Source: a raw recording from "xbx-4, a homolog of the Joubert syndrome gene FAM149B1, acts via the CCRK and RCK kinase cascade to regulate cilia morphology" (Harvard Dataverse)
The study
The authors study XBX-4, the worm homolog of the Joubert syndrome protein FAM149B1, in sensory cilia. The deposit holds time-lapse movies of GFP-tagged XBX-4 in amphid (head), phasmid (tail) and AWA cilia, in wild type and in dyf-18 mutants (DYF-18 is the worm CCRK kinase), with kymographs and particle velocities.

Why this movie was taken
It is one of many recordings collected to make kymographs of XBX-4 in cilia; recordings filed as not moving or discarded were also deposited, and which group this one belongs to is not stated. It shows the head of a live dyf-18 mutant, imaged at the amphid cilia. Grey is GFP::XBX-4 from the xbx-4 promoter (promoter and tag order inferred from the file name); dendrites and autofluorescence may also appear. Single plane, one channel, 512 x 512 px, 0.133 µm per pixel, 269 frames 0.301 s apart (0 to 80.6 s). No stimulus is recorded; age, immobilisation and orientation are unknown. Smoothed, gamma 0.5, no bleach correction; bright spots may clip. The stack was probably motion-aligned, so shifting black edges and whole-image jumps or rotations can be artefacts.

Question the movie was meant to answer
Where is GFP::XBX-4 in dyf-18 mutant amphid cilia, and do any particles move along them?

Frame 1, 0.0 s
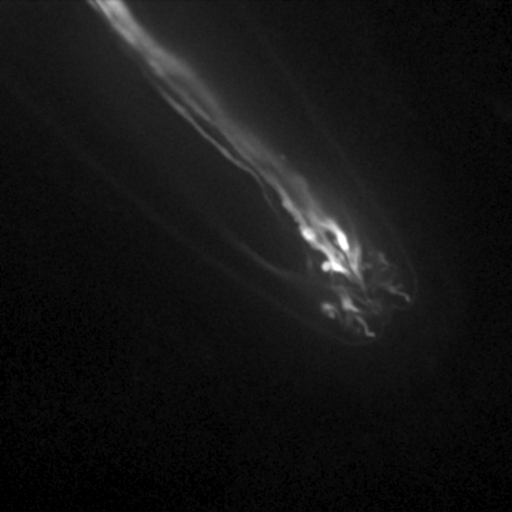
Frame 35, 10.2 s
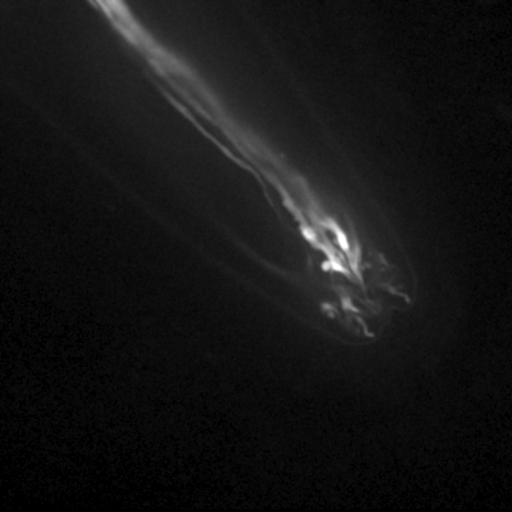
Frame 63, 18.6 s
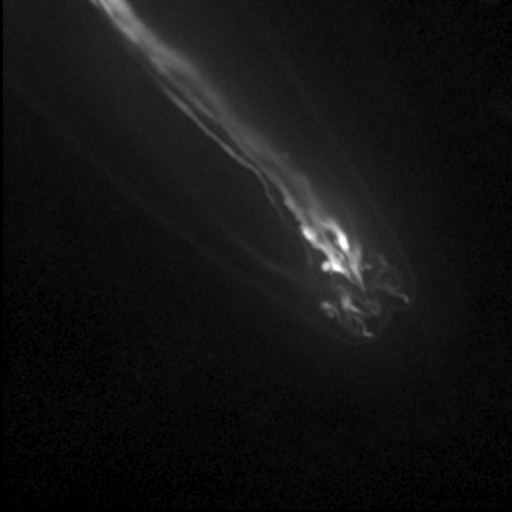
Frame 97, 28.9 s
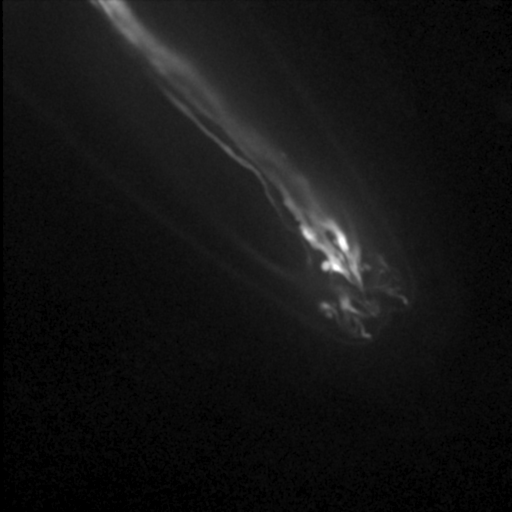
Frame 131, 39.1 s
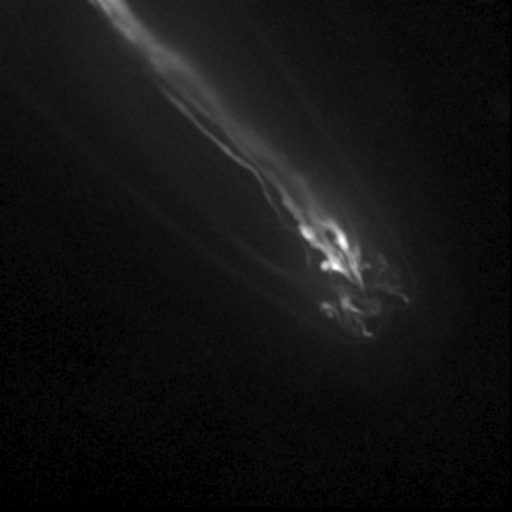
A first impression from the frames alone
GFP::XBX-4 is concentrated in the dyf-18 endings, with no visible traffic in or out. Seen: the swellings are the brightest sites throughout, the dendrites are dimmer and evenly filled, and no packet moves along either the dendrites or the strands. The earlier comparison found endings roughly five times or more brighter than dendrites in four dyf-18 movies, against about equal to 1.5 times in two wild-type movies. Established: DYF-18/CCRK helps regulate IFT and ciliary length. Inference: without DYF-18, XBX-4 may be held at the base, either because it fails to load onto trains or because returning protein is not cleared. Alternatives are neurite overlap, overexpression and a different focal plane.

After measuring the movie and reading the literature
A cilia protein is brightest at nerve endings
In the four movies examined of worms lacking the kinase DYF-18, a tagged cilia protein is brighter in the nerve endings at the base of the cilia than along the dendrites, but one of two normal worms comes close to the same contrast, and the movies cannot show whether the protein is trapped there or whether its transport differs from normal.

The test that would separate a dyf-18 effect from ordinary basal enrichment could not be run: there is no base marker, z-stack, free GFP control or photobleaching in the deposit, and only two wild-type movies were available.

What is seen is simple. In the dyf-18 mutant the endings behind the nose, where dendrites give rise to cilia, are the brightest GFP::XBX-4 sites, about three times the brightest dendrite stretch. Unclipped frames agree, and endings and dendrites fade almost alike. The ending peak also exceeds the brightest dendrite in the other three dyf-18 movies (2.1-2.9), and in one of two wild-type movies (0.9 and 1.8).

The genotype contrast is therefore weak. All four dyf-18 medians exceed both wild-type medians, a 1 in 15 result by rank. Frame ranges overlap, only three of four exceed both wild types on summed signal, and a wild-type neurite path at 5.1 exceeds three of five dyf-18 paths. The fivefold difference described earlier depends on which dendrite stretch is chosen; in 109 that ratio changes threefold within one movie. Ending windows were set by eye.

Processing matters. The movie is a single plane, so endings stacked in depth can add up and dendrites can leave focus; either could produce much of the contrast. Averaging did not create the basic pattern, which is measured in single frames. Lateral width is not larger at the endings in four of five dyf-18 paths, but depth is unknown.

Traffic is unresolved. Fast particles of 10% contrast would have been seen in the main dendrite and right strand, and were not. Yet four of seven dyf-18 paths, against none of five wild-type paths, gave slow signals at 0.3-0.5 um/s above the shuffled maximum. In 103 these overlap flagged pose changes; in the main distal strands they overlap bands that look like nose or focus movement, which the pose detector mostly did not flag; strand L is marginal and unexplained.

Retention through failed loading or clearance is untested. Signal ahead of the endings persists in all four dyf-18 movies, arguing against a complete block of entry.

I favour ordinary basal enrichment exaggerated by optics (about 60%), over a dyf-18-dependent build-up (25%) or larger endings (15%). These are judgements.

The source paper was unreadable; its record says XBX-4 velocities were quantified. The nearest opened paper shows transport proteins mislocalising in other worm cilia mutants. What would be new, XBX-4 build-up at dyf-18 endings, is not established here.

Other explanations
1) True dyf-18-dependent build-up at the bases (about 25%). For: 4 of 4 versus 2 on median peak ratio. Against: 1 in 15 by rank, overlapping frame ranges, sums and single-neurite values, unmatched orientation and focus. Retention by failed loading or failed clearance is untested. The windows ahead of the endings stay labelled in 4 of 4 dyf-18 movies (0.15-0.57 of ending peak; wt130 0.20), which argues against a complete block of entry, though neighbouring structures may contribute.
2) Larger endings holding more GFP at the same concentration (about 15%). For: swellings are visible. Against: FWHM not larger in 4 of 5 paths; depth unmeasured and overlap possible.
3) Clipping: does not explain it, since it lowers the ratio and unclipped main frames give 3.1; 096 has no wholly unclipped frame and 103 has only 2.
4) Bleaching: unlikely, ending and dendrite fade almost alike in main.
5) Single-plane projection of overlapping neurites: not excluded.

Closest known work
Nearest opened: PMC2268012 (opened): C. elegans IFT proteins fail to enter or mislocalise in dyf-11, and DYF-11::GFP accumulates in cilia of che-11; same kind of mislocalisation, different gene and protein. Left as possibly new: XBX-4 itself at dyf-18 endings, which is not established here and may be in the unread source paper.
PMC9391949 (opened): dyf-18 loss elongates cilia, XBX-4 regulates DYF-18; uses myr-GFP, no XBX-4 localisation in the passages read. PMC13126320 (opened): xbx-4 behaviour; no dyf-18 match. PMC11217292 (opened): DYF-5 loss restores cilia in OSM-3CA; different cargo. PMC5846859 (opened): only a reference on DYF-5 and kinesin docking matched. PMC8500422 (opened): no FAM149B1 match; abstract concerns tips in human-type cells. PMC11412320 (opened): Ccrk-Mak/Ick at tips in mouse. PMC10281263 (opened): interview citing the source paper. PMC8492061 (abstract only): ciliary cargo and the periciliary compartment. PMC8692433 (tried, not readable).

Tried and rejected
Ending / median bundle as a genotype measure: rejected, it varies threefold within movie 109 and reaches 34 where dendrites are blurred. Clipping and bleaching as the cause in the main movie: rejected. Lateral width as the cause: not supported in 4 of 5 paths; depth untested. 'No traffic' as a firm negative: not kept, since 4 of 7 dyf-18 paths exceed the shuffled maximum. Calling those signals movement artefacts: supported by pose flags for 103, only by the look of the kymographs for main distal and tip, and unsupported for strand L.

